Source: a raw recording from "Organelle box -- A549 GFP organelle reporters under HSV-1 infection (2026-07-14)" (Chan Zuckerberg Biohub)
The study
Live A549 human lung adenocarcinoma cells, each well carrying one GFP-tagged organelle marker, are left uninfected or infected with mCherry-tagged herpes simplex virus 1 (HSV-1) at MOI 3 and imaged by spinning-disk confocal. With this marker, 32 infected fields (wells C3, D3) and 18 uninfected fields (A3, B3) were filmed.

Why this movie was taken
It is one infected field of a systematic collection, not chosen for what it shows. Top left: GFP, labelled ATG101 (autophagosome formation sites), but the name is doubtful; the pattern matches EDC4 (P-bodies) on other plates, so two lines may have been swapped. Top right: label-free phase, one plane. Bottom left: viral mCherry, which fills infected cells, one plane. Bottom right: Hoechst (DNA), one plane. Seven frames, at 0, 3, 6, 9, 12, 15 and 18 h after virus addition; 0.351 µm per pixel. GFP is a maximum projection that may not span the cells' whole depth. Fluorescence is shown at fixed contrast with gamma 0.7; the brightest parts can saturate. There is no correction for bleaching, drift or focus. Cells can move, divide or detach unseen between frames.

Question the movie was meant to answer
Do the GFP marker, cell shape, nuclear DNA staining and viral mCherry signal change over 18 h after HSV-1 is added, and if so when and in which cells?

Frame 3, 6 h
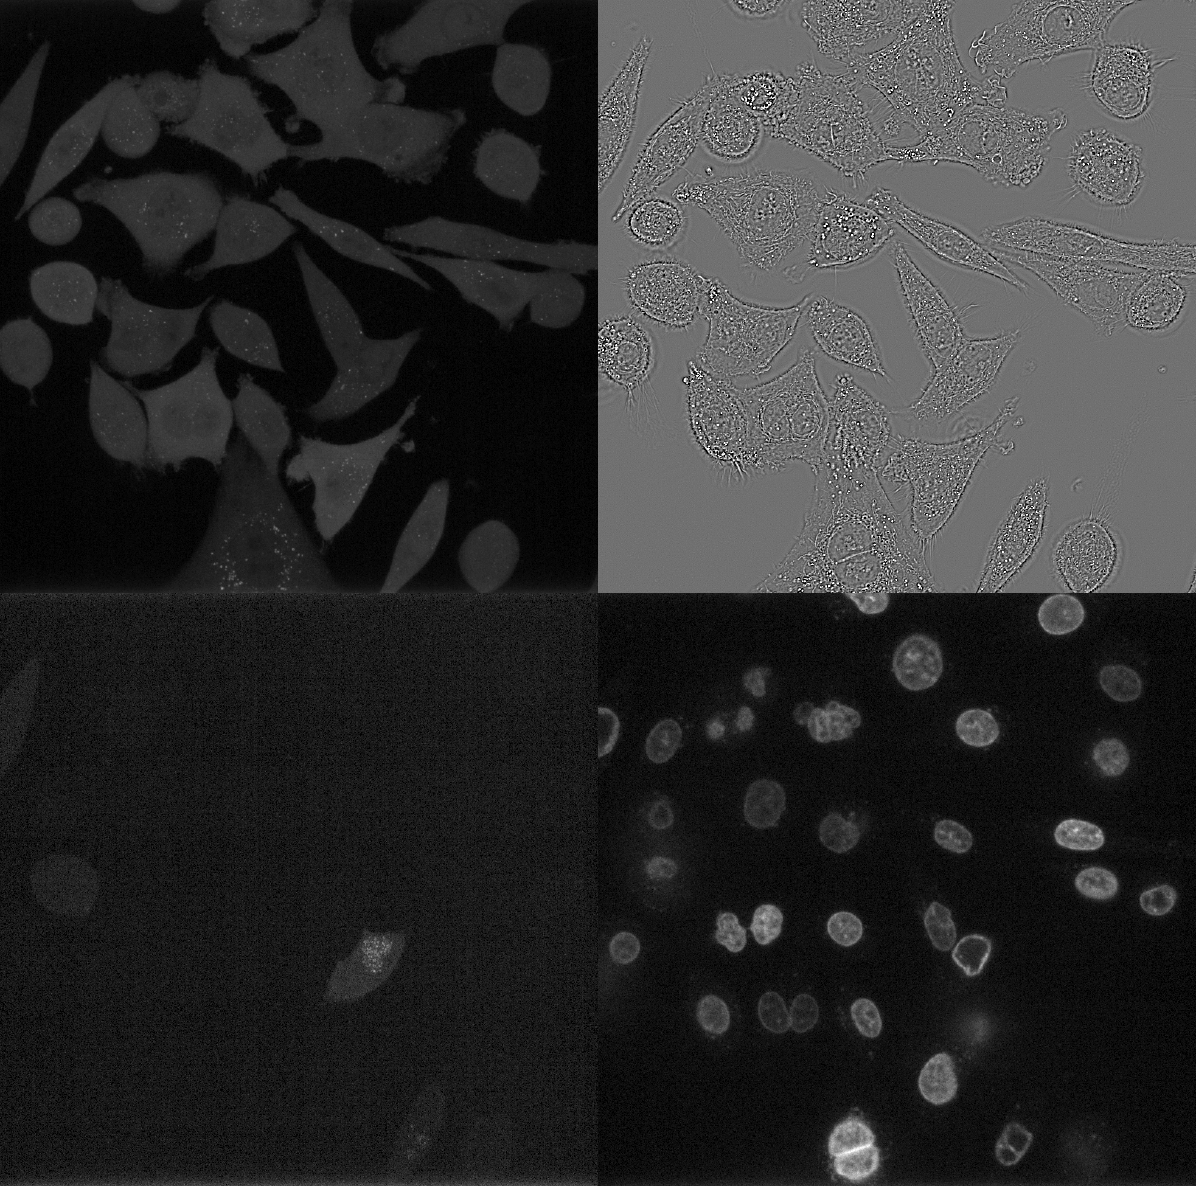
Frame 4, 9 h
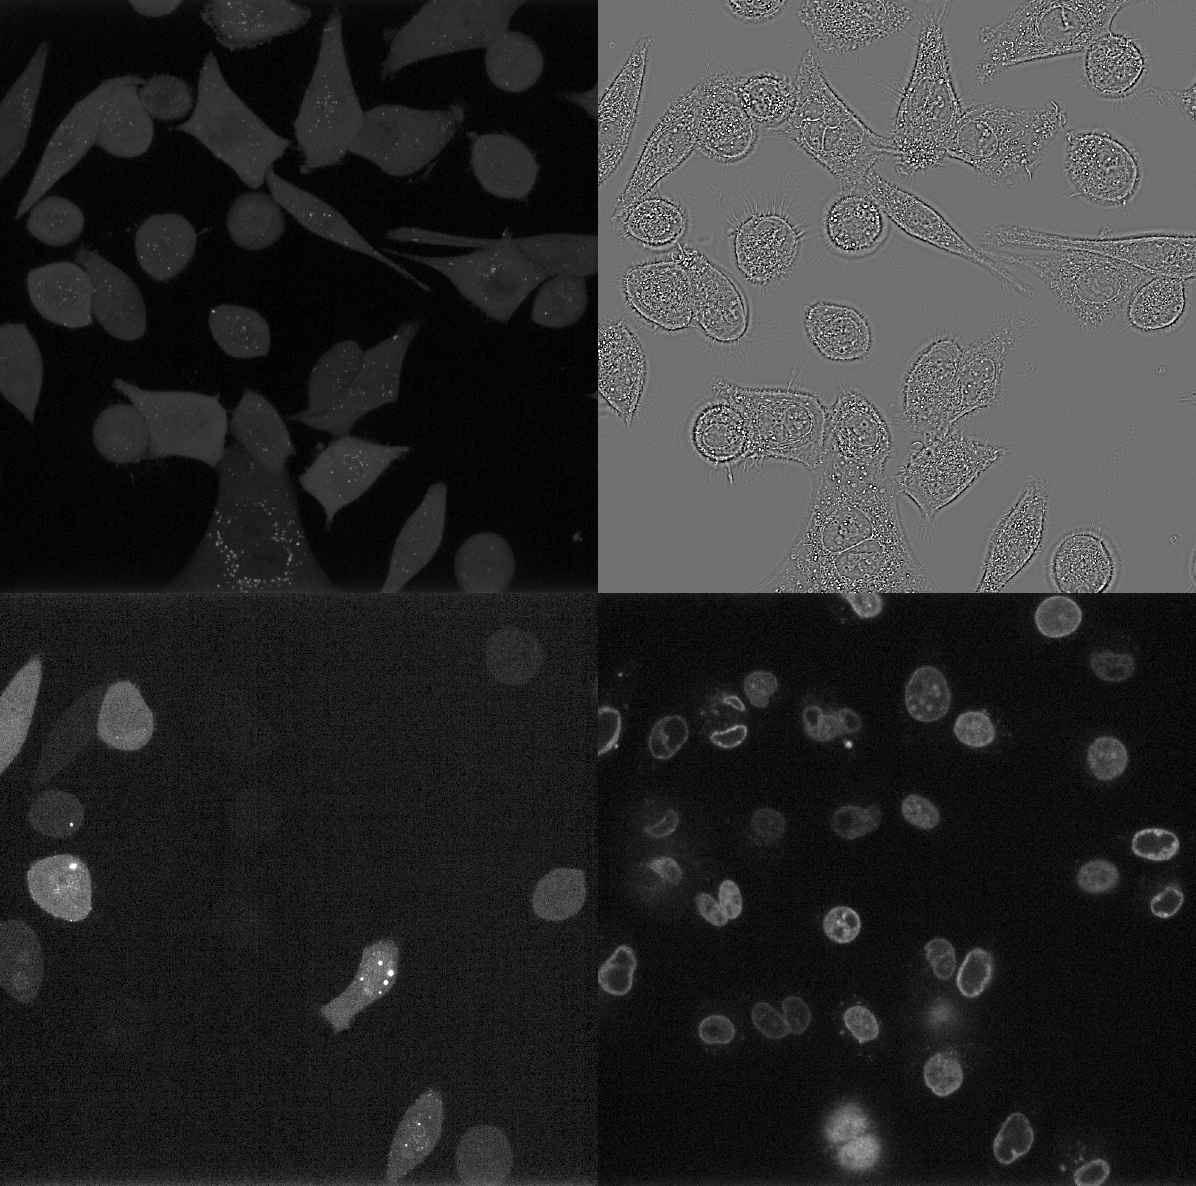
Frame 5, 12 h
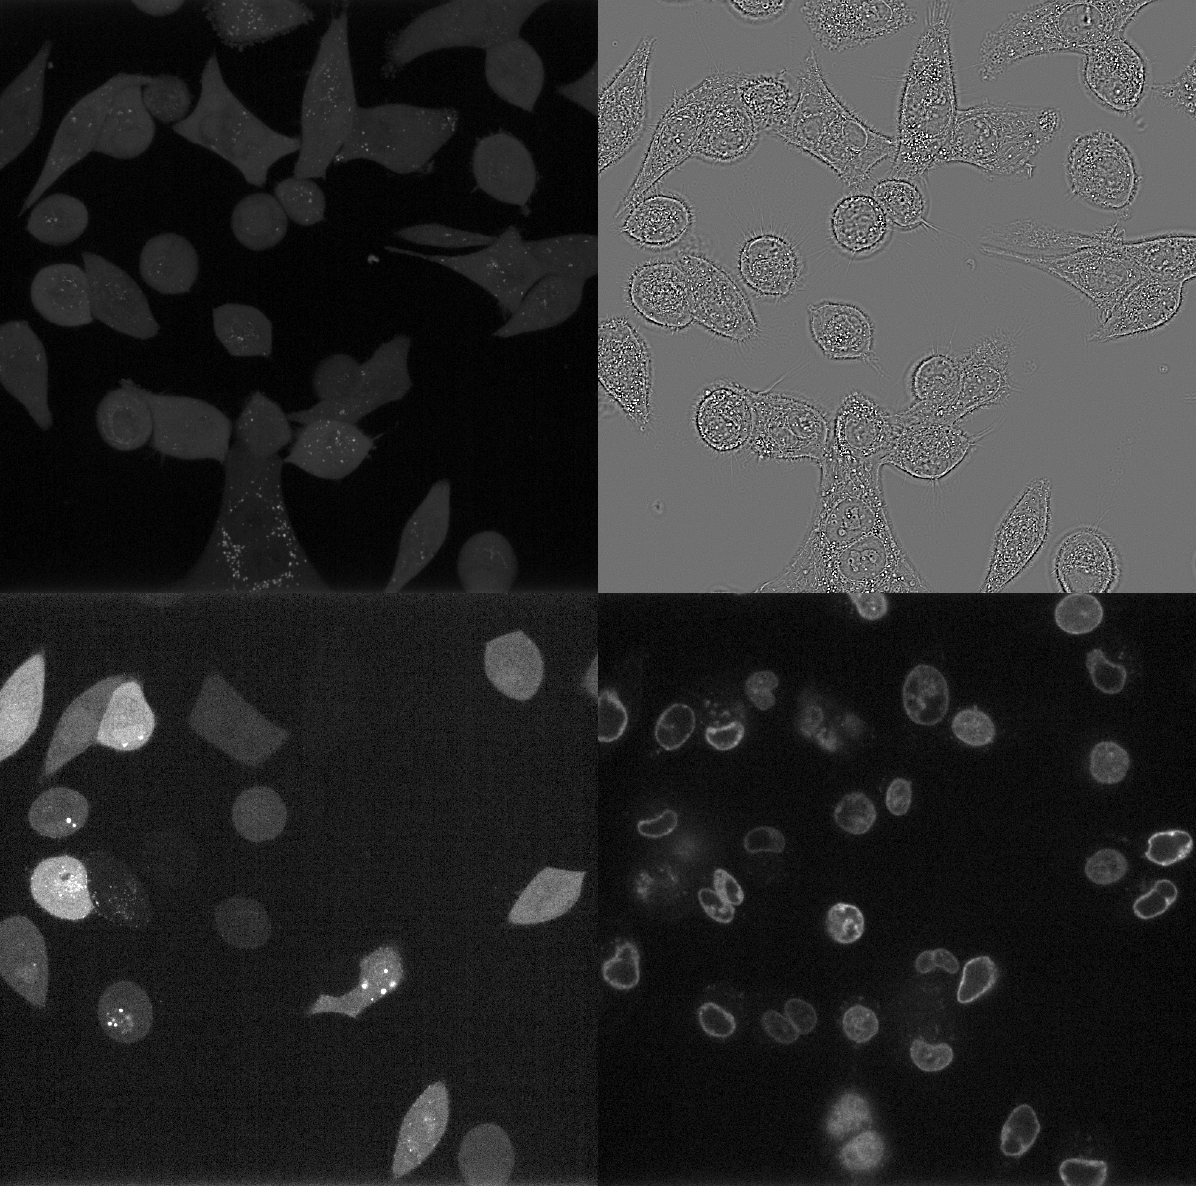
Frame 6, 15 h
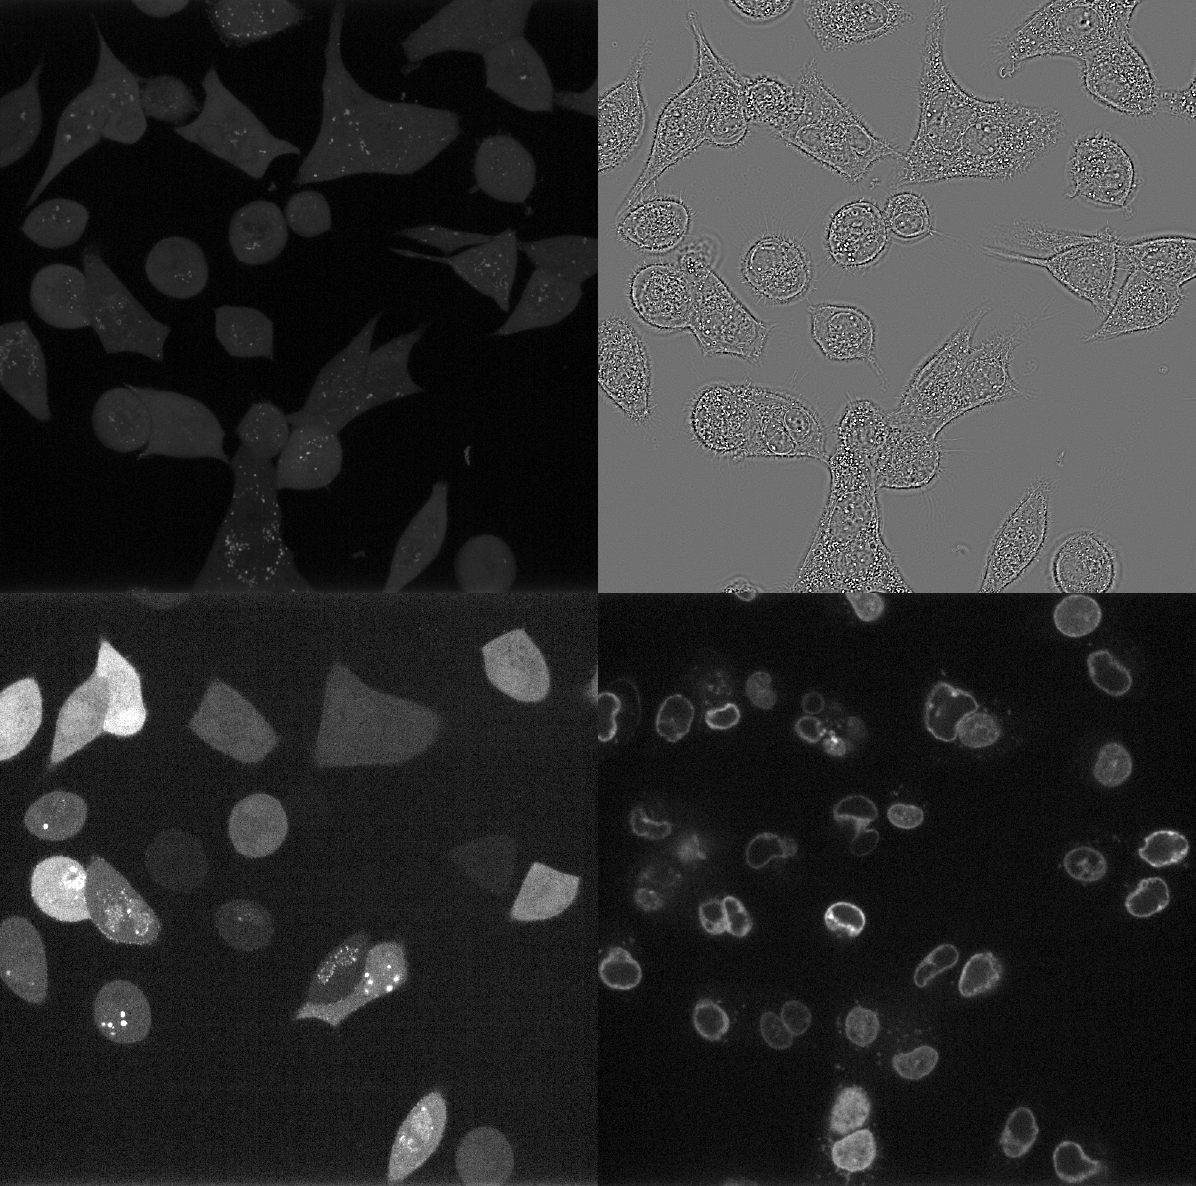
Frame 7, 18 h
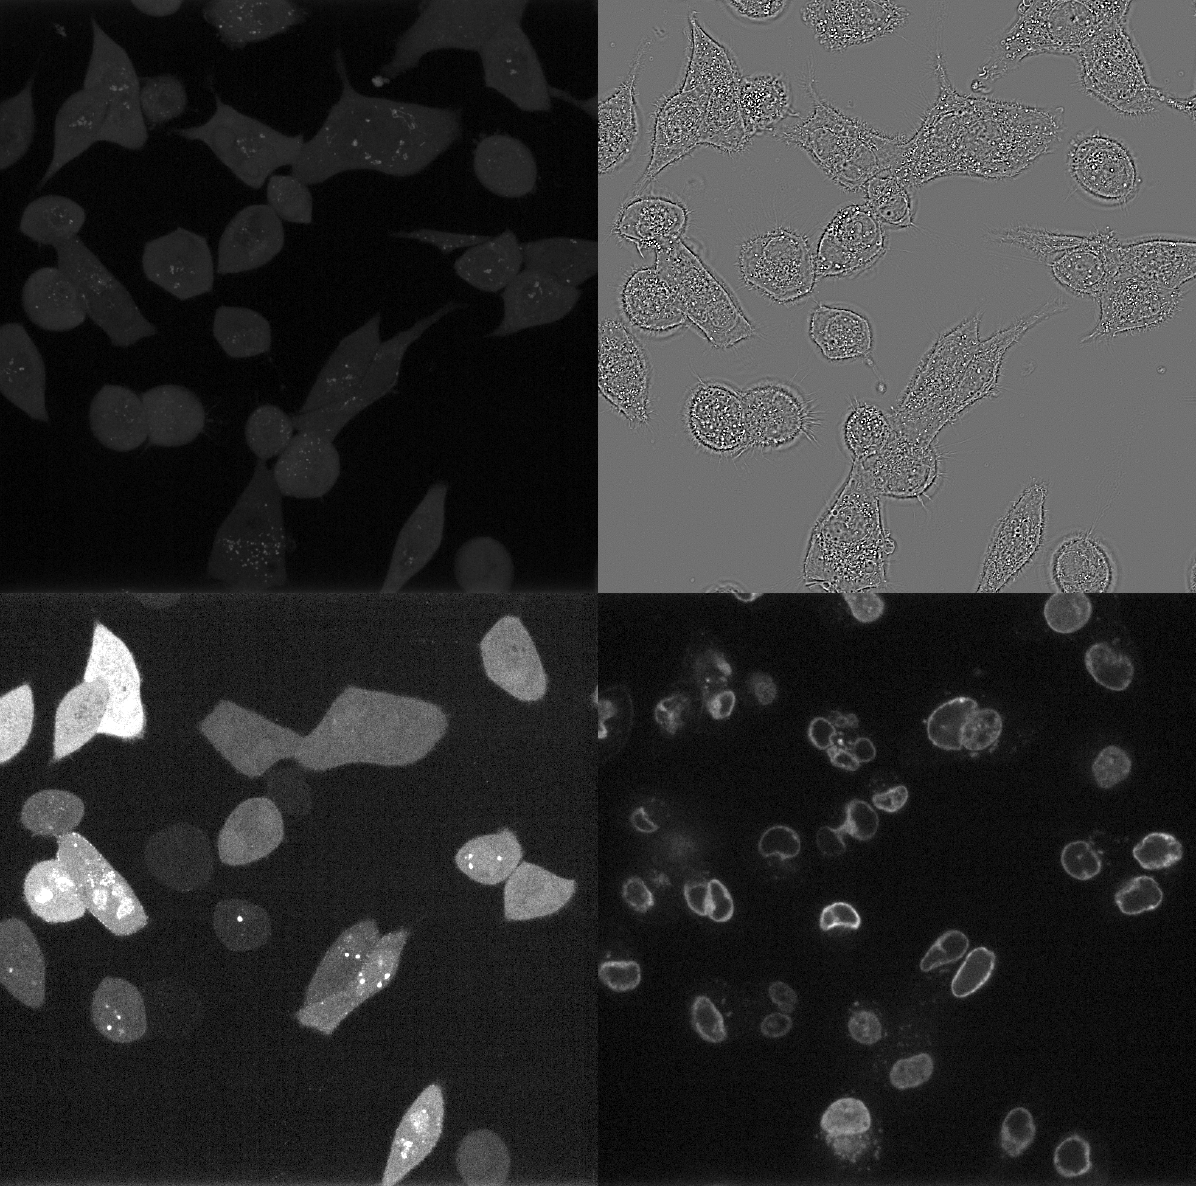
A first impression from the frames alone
Neighbouring cells may share the same mode of viral mCherry: punctate beside punctate, diffuse beside diffuse. Seen: two late cells begin with mCherry puncta and little diffuse signal (binucleate cell at 12 h, later central right cell at 15 h). Each touches an earlier positive cell that also carries puncta or nuclear foci. In the upper field, the upper left pair and the multilobed/fused pair carry mainly diffuse mCherry. Inference: local spread could pass on a viral property, such as a variant that retains or has lost an assembling fusion protein, or a high particle dose. Alternatively, related host cells may respond alike. Counterexample: the triangular right-hand cell forms large foci beside a mainly diffuse cell. With so few pairs this is a lead, and chance is a real alternative.

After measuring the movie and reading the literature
Neighbouring infected cells do not reliably match
Two late-infected cells do start with dotted viral signal beside infected neighbours, but in four filmed fields only 1 of 50 touching pairs was clearly dotted in both cells when the signal first appeared, as chance predicts, and some cells change pattern within hours.

HSV-1 remodels the nucleus, and a viral fluorescent protein may look diffuse, finely speckled or clumped there. The first reader saw two late-infected cells starting with puncta beside punctate neighbours, and diffuse cells beside diffuse ones, and asked whether spread passes on a viral property.

Two limits first. The viral-property idea cannot be tested here: no sequencing, no plaque purification, one mCherry plane, four of 32 infected fields. And one measurement goes against my reading: when any single punctum at any time counts, 37 of 50 touching pairs agree against 26 expected (P=0.001). It survives adjustment (P=0.019), stratifying by Hoechst sharpness and removing saturated frames.

The cells are real. The binucleate left cell has 10 puncta at 12 h, the later central right cell 12 nuclear puncta at 15 h, the upper fused pair none. The uninfected field has no such signal.

Clear punctate onset, however, is not shared. Among 104 cells and 50 contact pairs, one pair was punctate in both cells, ten mixed and 39 both diffuse; 0.7, 10.2 and 39.1 were expected (P=0.56). The other three fields held no such pair. Power is modest: 0.83 for 70% copying, 0.46 for 50%. The single pair is the central right one. In the left pair the earlier cell has no puncta at 6 h, but is too dim to be sure, and two at 9 h; three of the binucleate cell's ten puncta lie outside the nucleus within about 5 px of that neighbour. They may be incoming particles, overlap or early assembly; one plane cannot tell.

The pattern is not wholly stable. Of 68 well-exposed cells, 11 gained puncta after a diffuse start, though 50 stayed diffuse. Fine puncta give way to fewer, larger foci, and are rarely detected in the brightest cells. A single plane and saturation could therefore hide puncta, but did not create those seen inside unsaturated nuclei. Stage, expression level and cell-to-cell variation are my best explanation; the cause is untested.

The loose concordance may reflect shared surroundings or ancestry, unmeasured. It weakens as the threshold rises and gives no evidence of a transmitted viral trait.

There is no source paper. Nearest is PMC3432071: tagged-capsid HSV-1 nuclei change from single to grainy to aggregated, and particles pass to neighbours. Whether this mCherry is a capsid fusion is unknown. My searches showed no neighbour-concordance test.

Verdict: puncta genuine and ordinary; neighbour rule not established. Scoring all 32 fields with one threshold fixed beforehand would settle it.

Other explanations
1. Neighbours weakly resemble each other through shared local conditions, height or ancestry (about 20%). For: 'ever >=1' 37 of 50 concordant against 26 expected, P=0.001; 0.019 with covariates, 0.001 sharpness-stratified, 0.002 unsaturated. Neighbours' Hoechst sharpness correlates, r=0.32, so local focus is shared. Against: Hoechst sharpness hardly differs between punctate and other cells (0.196 v 0.192) and stratifying by it does not remove the excess; the excess fades at >=3 puncta; six definitions tried. Cell height and ancestry unmeasured. M9 and M10 already touch at 6-9 h, but that does not show they are sisters.
2. Spread of a heritable viral variant or lost fusion (about 3%). For: reversion of some VP26 fusions to non-fluorescent virus is reported. Against: some cells change class within hours; d (1 punctum at onset) touches g (13) and h (19); strict onset is not concordant. At MOI 3 most cells should be directly infected (inference). No sequence tested.
3. Many incoming particles from the neighbour, for M6 only (about 7%). For: 3 of 10 peaks lie outside the nucleus within about 5 px of M5; GFP-VP26 particles reaching a neighbour's nucleus are published. Against: one cell, one plane; 6 of 10 peaks are inside the nucleus mask; overlapping edges of M5 would look alike. M10's puncta are all nuclear.
4. All puncta artefact (about 2%). Against: puncta are seen in unsaturated cells inside Hoechst outlines and not in the uninfected field.

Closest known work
Nearest: PMC3432071 (opened): VP26-tagged HSV-1; nuclei classed none/single/grainy/aggregate over 4-12 h, varying with tag, cell type and time; GFP-VP26 particles spread to neighbouring cells. Same: nuclear puncta and aggregates that change with time. Differs: fixed cells, known fusion; no neighbour-concordance test in the passages read. What would be left as new is only neighbour concordance, not established here.
PMC4664988 (passages): review; capsid-fusion aggregates depend on expression and dimerisation.
PMC5977239 (passages): HSV-2 VP26 fusion; notes some earlier fusions reverted to non-fluorescent virus.
PMC5977213 (passages): fluorescent HSV-1 mixtures during intercellular spread; colour, not localisation.
PMC7948757 (passages): HSV-1 stages classified from reporter localisation; different fusions.
PMC6570482, PMC10901367 (not opened; abstracts): single-cell HSV-1 heterogeneity.

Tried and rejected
Automatic segmentation merged or split touching cells; replaced by hand-seeded watershed, still imperfect for a few touching cells (M6 and M15 at 18 h, other4 cells 4 and 23) and for dim cells. A check stopped before its table and was rerun as 15. Contact gap of 30 px: 'ever' concordance above chance (P<=0.015) but both-punctate pairs not (P 0.13-0.37). Onset-stratified permutation: ever >=2 P=0.006, ever >=3 P=0.05, onset >=3 P=0.44. Focus explanation of the loose excess tested by Hoechst sharpness: not supported. Saturation tested by excluding frames: loose excess remains, >=2 weakens to 0.08. A high correlation between two fields of one well (0.77) was checked visually: different nuclei. Ancestry not testable: no division history before 0 h and 3 h sampling.

